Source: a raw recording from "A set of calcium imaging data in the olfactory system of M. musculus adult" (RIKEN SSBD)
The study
The authors use in vivo two-photon calcium imaging in adult mice at several levels of the olfactory system (sensory neurons, their axon terminals, mitral/tufted cells) to compare activity during nasal airflow and during odors at several dilutions.

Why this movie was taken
It is one of many odor trials, not chosen for what it shows. The mouse is living and tracheotomized, with artificial sniffing (one cycle per 0.6 s, inferred). GCaMP3 (brighter when calcium rises) reports mitral/tufted cells, inferred to be dendrites in glomeruli. The odor is acetophenone 1:100 (inferred from the file label), given for 12 s; onset at about 55 s is inferred from other trials, not recorded. Both panels show the same 417 x 24 µm strip, 0.66 µm per pixel. Top: gray fluorescence. Bottom: dF/F against the mean of 48-53 s, blurred by 4 µm: black no change, red +30%, yellow +80%, white +150% or more, blue -25%, cyan -50%. There are 267 frames, 0.105 s apart, each the mean of 3 scans, covering 48.0-75.9 s of an 81 s recording. Motion and bleaching are not corrected; no sniff trace is supplied.

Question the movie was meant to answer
Does mitral/tufted cell calcium change around odor exposure, where along the strip, when, and does it follow the sniff cycle?

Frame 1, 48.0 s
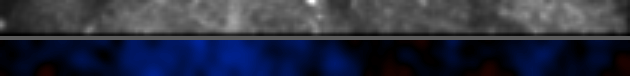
The strip crosses the olfactory bulb's input layer, where mitral and tufted cells probably spread their apical dendrites inside glomeruli. GCaMP3 fills mottled patches of fine neuropil separated by dimmer gaps. Three patches are about 50 to 75 µm across, fitting single glomeruli cut by the 24 µm strip; the broad near half is about 150 µm wide and may hold more than one. From other work, each glomerulus gathers axons from sensory neurons expressing one receptor type. Their glutamate depolarizes the dendrites, directly and through external tufted cells, and calcium enters through voltage-gated channels and NMDA receptors, while periglomerular and granule cells provide inhibition. Airflow alone can drive this circuit, since sensory neurons also respond to air pressure [PMC8007577], so artificial sniffing may impose a rhythm before any odor. Acetophenone will test which glomeruli add excitation or suppression to that background.

Odor is not expected for about 7 s, so this is the resting, airflow-driven state. Calcium is about 8% below its own 5 s average across the near half and more weakly low in a patch near the far end, while the tissue between stays at average. The dendrites may be in a trough between sniff-driven rises, but slow drift or a small focus shift could also lower the signal, and one frame cannot separate these.

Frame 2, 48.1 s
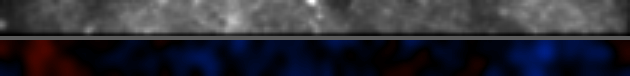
The mitral/tufted dendrites show no coordinated response yet. Over 0.1 s, the broad stretch of bright neuropil that was below its own average returns most of the way to it, from about -8 to -3%. A patch at the near end goes from close to average to slightly above, while the far-end patch dips a little further.

A return this quick argues against slow drift as the reason for the low signal in the broad stretch. GCaMP3 can begin to brighten within about 100 ms of calcium entry, so one sniff-driven volley of input could lift it. The opposite changes could then mean that glomeruli follow the airflow at different phases, or that local inhibition differs between them.

Sideways tissue movement is a poor alternative, because the fine texture of the broad stretch stays in place to within about 0.1 µm. A small change of focus is harder to exclude. A sniff rhythm would have to show these patches rising and falling again about every 0.6 s.

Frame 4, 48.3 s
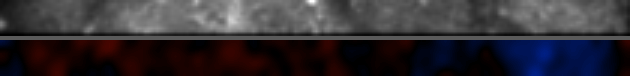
The mitral/tufted dendrites in the near half of the strip have moved together from slightly below to slightly above their resting average, while the patch at the far end stays low. Most of the rise comes within the first 0.1 s and then levels off, and each deviation is only a fraction of the 30% step.

This is still well before the expected odor, so a weak airflow-driven input is a reasonable guess: rising for about 0.2 to 0.3 s fits half of a 0.6 s sniff cycle. The low signal at the far end, about 8% down, largely fills one bright neuropil patch and stops near the dim gap beside it, as expected if that glomerulus has its own input or local inhibition. Its persistence makes it look less like a fast sniff-phase difference and more like slower activity or a focus offset. The texture stays within about 0.2 µm of its place, so only a focus change could mimic signals this weak, and no full cycle has been seen.

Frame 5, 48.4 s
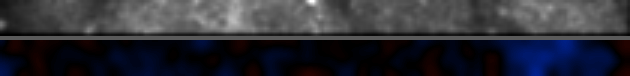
The mitral/tufted dendrites in the near half of the strip have lost their small shared rise within 0.1 s. They now sit near their resting average, in a patchy mix of slightly high and slightly low spots that follows no glomerular outline.

The loss is quick but small, about 4% of the fluorescence, so it does not rule out a calcium signal. GCaMP3's reported decay constant is near 150 ms when calcium starts high [PMC4429559]. Dendrites that hold some calcium throughout the cycle could therefore lose a few percent in one 0.1 s step as a weak airflow input pauses. A brief focus change or noise remains possible, and less than one cycle has been seen.

The far-end patch behaves differently: it stays low across the same bright neuropil while the rest fluctuates. That persistence could reflect lower resting calcium in one glomerulus's dendrites, from weaker input or stronger local inhibition, but a local focus offset would look the same. Neither region has completed a sniff cycle so far.

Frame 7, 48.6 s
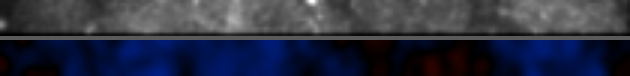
The mitral/tufted dendrites in the near half of the strip have sunk below their resting average again, to about -6% by 48.5 s and -7% by 48.6 s. Much the same bright neuropil was low at 48.0 s, so the low state has returned after about 0.6 s, the inferred sniff period.

This strengthens the sniff reading: the fall has continued over about 0.3 s rather than ending at once, which GCaMP3 could follow as calcium is cleared between weak airflow-driven inputs. The neighbouring neuropil toward the far end stays at average, so not all glomeruli share the fall. The far-end patch remains about 7% low without an obvious cycle.

One repeat is not a rhythm, and pulsation from breathing or heartbeat could shift focus similarly, although the near half's texture moves by less than 0.2 µm. If sniffing drives it, the near half should rise again within about 0.3 s.

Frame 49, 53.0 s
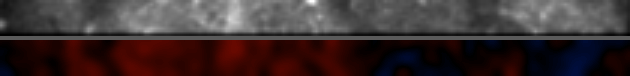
The mitral/tufted dendrites are still in their resting state, but their weak fluctuation is now a clear rhythm. The near half crests every 0.6 s from 48.8 to 53.0 s, eight times in a row, swinging roughly 6% either side of rest, which matches the inferred sniff period. Airflow-driven sensory input probably adds a little calcium each cycle, which the dendrites then clear. The near end follows at less than half that size, and the neighbouring neuropil toward the far end is essentially flat, so that glomerulus probably receives little airflow drive.

The far-end patch keeps a slower, irregular course of its own. Its early dip ends by 49.2 s, it rises to about 8% near 50.8 s and is about 5% low at 52.8 s. A lasting deficit there is therefore unlikely, and slow spontaneous activity in one glomerulus is a reasonable guess.

The rhythm moves the texture by only about 0.1 µm, and a focus pulsation should not spare the flat glomerulus beside it, so tissue movement is a weaker explanation. No sustained change has appeared, leaving a fluctuating baseline against which to judge the odor.

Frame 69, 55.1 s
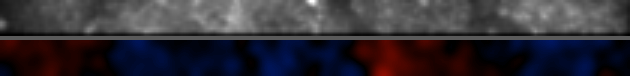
The mitral/tufted dendrites still show weak cycling without a clear odor response, although the expected onset is about now. The near half crests at 53.7, 54.3 and 54.8 s, to about 9%, and is low again by 55.1 s. These crests keep the 0.6 s spacing from the high at 53.0 s, strengthening the case for a rhythm locked to airflow.

The near end stays high about 0.1 to 0.2 s longer in this last cycle, although across the resting period it cycles nearly in step with the near half, so a fixed delay is not established. The neuropil toward the far end remains flat until 55.0 s and then lifts to about 6% at 55.1 s, beyond its earlier fluctuations of 2 or 3%.

The far-end patch dips to about 9% below rest at 54.7 to 54.8 s. A similar dip came at 53.1 to 53.6 s, both before the estimated onset, so these look like the patch's slow spontaneous activity rather than odor-evoked inhibition. The neighbouring rise at 55.1 s must outlast a sniff to count as an odor response.

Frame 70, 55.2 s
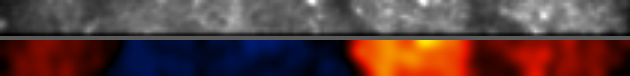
The mitral/tufted dendrites have begun a strong, glomerulus-specific calcium response, almost certainly to acetophenone. Within 0.1 s, the neighbouring neuropil rises from about 6% to about 50% above rest, and nearly 60% in places, across a block roughly 70 µm wide, with sharp edges at the dim gaps, as expected for one glomerulus. The far-end patch switches from slightly low to about 15% high, and up to 25% in places. The near end starts to climb too, from 4 to 12%, while the near half stays slightly low.

Sensory neurons whose receptors bind the odor are probably firing together, and their glutamate, amplified by external tufted cells, opens calcium routes throughout the shared dendritic tufts. The raised patch at 55.1 s was probably the foot of this response. Its size and sharp borders far exceed the earlier fluctuations, and the texture has not shifted enough to produce it. The far-end reversal makes odor-evoked inhibition there still less likely. Whether the response persists or follows each sniff remains open.

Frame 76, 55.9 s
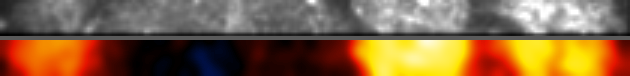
The acetophenone response now involves at least three glomeruli, each with its own time course. The first-responding glomerulus climbs to about 85% by 55.5 s, sags to about 67% around 55.7 to 55.8 s, then jumps to about 100% at 55.9 s. Its two steep rises lie about 0.6 s apart, one sniff, so a second odor-laden inhalation has probably added calcium before the first load was cleared. The near-end glomerulus makes its steep rise about 0.1 s later, peaks near 70% at 55.6 s and falls to about 50%. In other work, onset latencies of odor responses differ between glomeruli within about 150 ms [PMC6397951]. The far-end tufts instead build to about 70% by 55.7 s and hold there, which could reflect slower receptor recruitment, longer firing or weaker inhibition.

The broad near half rises only weakly, to about 16% at 55.6 s, then returns to near baseline. That timing continues its earlier cycle, so it probably follows airflow with a little odor excitation, although stray light from active neighbours could contribute.

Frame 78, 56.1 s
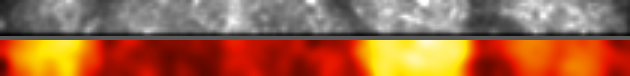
The odor-driven tufts now move in opposite directions, consistent with a second sniff reaching glomeruli at different phases. The near-end glomerulus climbs from about 50% back to 70%, roughly 0.5 to 0.6 s after its last peak, so fresh sensory input is probably adding calcium. The first-responding glomerulus peaks at 56.0 s, just above 100%, then barely falls. The far-end tufts drop from about 70% to below 50% in 0.2 s with no second crest, so my suggestion of longer firing or weaker inhibition there now looks doubtful.

The near half rises across its whole width to about 20%, around 0.6 s after its previous rise. This exceeds its resting swings, so I may have understated its odor excitation; weak receptor activation or lateral excitation could add to the airflow input.

Tissue rocking is a weak rival here. The first-responding neuropil had no sniff rhythm before the odor, and the far-end patch fluctuated slowly and out of step with sniffing. Movement alone should have imposed the cycle on both from the start.

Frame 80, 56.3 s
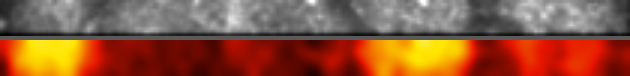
The mitral/tufted tufts are mostly coming down from the second odor-laden sniff, with the near-end glomerulus lagging. The first-responding glomerulus falls from about 100% to roughly 65%, and the far-end tufts from about 46% to 30%, as expected if sensory input is pausing while the dendrites clear calcium. The near-end tufts peak at 56.2 s, near 78%, about 0.6 s after their previous peak and 0.2 s behind the first responder. The near half crests with them at about 20% and fades to 14%. A glomerulus-specific delay in sensory input or inhibition could set this order. No such lag could be judged at rest, because the first responder then had no rhythm.

The first responder dims more on its side toward the near half than in its core, perhaps because its dendrites differ in drive. The near half's fall is no faster than its earlier resting cycles, so it needs no tissue movement to explain it. If sniffing drives the cycle, the first responder should rise again by about 56.6 s.

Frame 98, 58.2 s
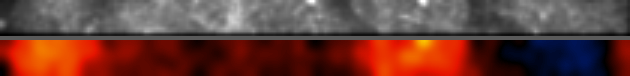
The glomeruli are separating into sustained and fading responders while acetophenone is presumably still flowing. The far-end tufts fall below 20% after 56.5 s. They make two small crests, near 11% at 57.0 s and 7% at 57.7 s, and then sit about 4% below rest. Dying crests fit fading sensory input; the final dip is no deeper than this patch's dips at rest, so inhibition from periglomerular or granule cells is possible but not shown.

The first responder still crests each sniff, but lower each time: about 107% at 56.0 s, 100, 85 and then 64% at 57.7 s, before reaching 28% at 58.1 s. A loss that accumulates sniff by sniff suggests adaptation of its sensory neurons or growing inhibition. The near-end tufts hold better, with crests of about 80% at 56.7 s and 64% at 58.0 s.

The near half swings more than at rest, up to about 33% at 57.3 s. It crests in step with the near end, and both follow the first responder by about 0.2 s in every cycle. This fixed order at a 0.6 s period supports sniff-locked input with glomerulus-specific timing.

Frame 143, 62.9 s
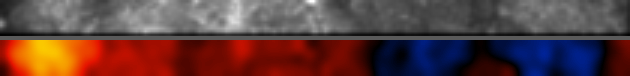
The glomeruli have diverged further while acetophenone is presumably still flowing. The first-responding tufts keep losing height with every sniff, cresting near 54% at 58.3 s, 42, 28, 17 and 9% at 60.7 s. They cross rest around 61 s and end about 3 to 6% low with almost no sniff cycling. The far-end tufts are mostly about 5 to 10% low, no deeper than their dips at rest but longer lasting, so delayed suppression there is possible rather than established.

The near-end tufts still swing between about 45 and 65%, so odor is still arriving. The near half crests with them near 29%, then falls below 10%, showing stronger cycling than at rest.

The first responder's smooth, sniff-by-sniff decline points to failing sensory input, perhaps because strongly driven receptor neurons adapt or because presynaptic inhibition cuts their glutamate release. A sudden depolarization block fits less well, unless neurons drop out one by one. In mice exposed to odor for 30 s, glomerular habituation mainly reflected reduced peripheral input [PMC4585128]. Lateral inhibition could explain the small dip below rest, which exceeds this glomerulus's resting variation. Uniform bleaching cannot explain these opposite changes.

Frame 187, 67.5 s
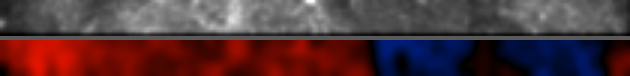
The near-end tufts are losing their odor drive, close to the estimated end of acetophenone at about 67 s. They still crest at 68% at 66.4 s and 58% at 66.9 s, but fall to about 22% by 67.3 s. At 67.5 s the near half crests again and the near end, which normally cycles in step with it, barely lifts. A sniff without odor would leave the near-end tufts only clearing calcium.

The near half keeps its rhythm: it crests at about 24% at 66.9 s, falls to 5% at 67.3 s and reaches only about 12% at 67.5 s. Airflow probably continues to drive it, while the amplitude that odor had added is going.

The first-responding tufts stay about 6% below rest without clear cycling, consistent with lasting loss of input or continuing inhibition. The far-end tufts rise slightly above rest near 66.0 and 67.1 s and dip between. These slow, irregular swings resemble their resting activity, so any suppression there is neither continuous nor tied to the sniff. Their texture stays in place while these swings occur, so sideways movement does not account for them.

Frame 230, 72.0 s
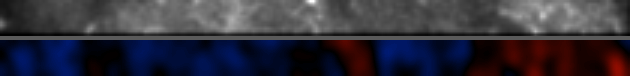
The mitral/tufted tufts have lost their odor-evoked excitation, about 5 s after the estimated end of acetophenone, which supports my reading that the odor drive was ending at 67.5 s. The near-end tufts, then at about 22%, reach rest by 68.3 s and now stay about 4 to 8% below it with little cycling. The near half again swings less than 10% either side of rest, cresting around 71.7 s and keeping the same 0.6 s beat, so odor had raised its mean level and swing on top of airflow input.

The first-responding tufts remain about 5 to 8% low. Both strongly driven glomeruli thus undershoot, suggesting adapted sensory neurons supplying less airflow input, or lingering inhibition; uniform bleaching fits poorly with the near half's recovery. The far-end tufts sink to about 12% low near 68.6 s, then touch rest at 69.1 s and rise to 5% by 72.0 s, over several tenths of a second each time. This is the slow, patch-wide fluctuation they showed at rest, not an opposite phase of the sniff. Narrow bands at neuropil borders stay raised; the texture has shifted only about 0.2 µm, too little to explain them, so dendrites there may remain weakly active, or focus has changed slightly.

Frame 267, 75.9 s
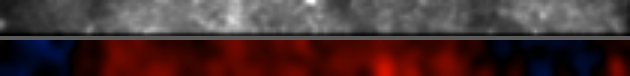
The first-responding tufts have regained excitation about 8 to 9 s after the estimated odor end, so the lasting input loss I considered at 67.5 s was reversible. They return from about 5% low to rest by 73 s, then climb to about 20% at 75.6 s, 35% in the brightest spots, before ebbing to about 10% by 75.8 s. Small crests at 74.4, 75.0 and 75.6 s lie one inferred sniff apart, about 0.2 s after the near half's crests, whereas during odor they came about 0.2 s before them. Airflow drive may be returning as sensory neurons recover or inhibition lifts, but this phase and size differ from both the flat resting state and the odor response. A rebound is therefore more likely than a simple return to baseline. The neuropil has not shifted sideways measurably, and its bright fine structures are probably dendrites regaining calcium, although a focus change is not excluded.

The near half crests at 75.3 and 75.9 s, one inferred sniff apart. The near-end tufts remain about 4% low, so recovery is glomerulus-specific. The far-end tufts dip to about 9% low at 74.7 s, then approach rest.

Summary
Odor-binding sensory neurons release glutamate into glomeruli, exciting mitral/tufted dendrites whose calcium brightens GCaMP3; local inhibition and calcium clearance oppose the rise. Before odor (48.0-55.1 s), the near half swung about 6% either side of rest every 0.60 s, the near end less, while the future first responder stayed flat and the far end drifted slowly. At 55.2 s the first responder rose to 50% within 0.1 s, and the far-end and near-end glomeruli began rising too. By 55.9 s all three were strongly active, at about 100, 70 and 50%, while the near half was near rest; it later cycled up to about 33%.

Their courses then diverged. The far-end tufts were below 20% after 56.5 s and near rest by 57.5 s. The first responder reached 107% at 56.0 s, then crested lower with each sniff and was below rest by 61.6 s. The near-end tufts stayed excited for about 12 s, then fell within a second from 67 s. Sustained sensory drive probably ended with the odor. By 75.6 s the first responder had risen again to about 20%.

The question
This movie answers it largely. Where and when are clear: calcium rises from 55.2 s in three patches about 50 to 70 µm wide with sharp, glomerulus-like borders, with transient, intermediate and sustained courses (58.2, 62.9 s). The sustained one ends near 67.3 s, matching a 12 s odor. Three further acetophenone trials of this field show the same three courses, so acetophenone is the likely cause, although its onset was not recorded.

Sniff-following is well supported in the near half: 46 crests from 48.3 to 75.3 s fit one 0.601 s clock to within 0.1 s, through rest, odor and recovery, and the other trials repeat it. The swings grow with odor, as GCaMP3 signals in other bulbs do [PMC4429559]. Sideways movement stays near 0.3 µm or less, and the neighbouring glomerulus was flat at rest, so tissue rocking is unlikely; a local focus change is not excluded. Without a sniff trace, the phase relative to inhalation is unknown. The first responder's undershoot of about 4 to 6% exceeds its resting variation; the far end's dips of about 10% hardly exceed those at rest.

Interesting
1. The first responder's crests shrank sniff by sniff (107, 100, 85, 64, 54, 42, 28, 17, 9%), fell below rest, then rose about 20% by 75.6 s; other trials show the same fading and a weaker late rise. Its sensory neurons may have adapted, as reduced peripheral input explained habituation to a 30 s odor [PMC4585128], or presynaptic inhibition may have cut their release. The gradual course makes sudden depolarization block less likely. The loss is certain, its cause not. Imaging axon terminals across dilutions, with GABA-B blockade, would help separate these.

2. The far-end tufts lost about 70% excitation in under 2 s, far sooner than the others. Fast adaptation or delayed local inhibition could do this. Lost excitation is clear; true suppression is not, because slow resting dips are nearly as deep. Airflow-off controls, longer baselines and local GABA-A blockade would test it.

3. During odor the near-end and near-half crests followed the first responder by about 0.2 s in every cycle, with lags of 0.17 to 0.20 s in all four trials. Glomeruli therefore probably carry sniff-phase timing, set by input or inhibition. The first responder's late crests instead came about 0.2 s after the near half's, so its phase may depend on the drive. Confidence in the odor lag is high, in the late phase low. Recording sniff phase, changing its rate and co-imaging a calcium-insensitive label would test this.

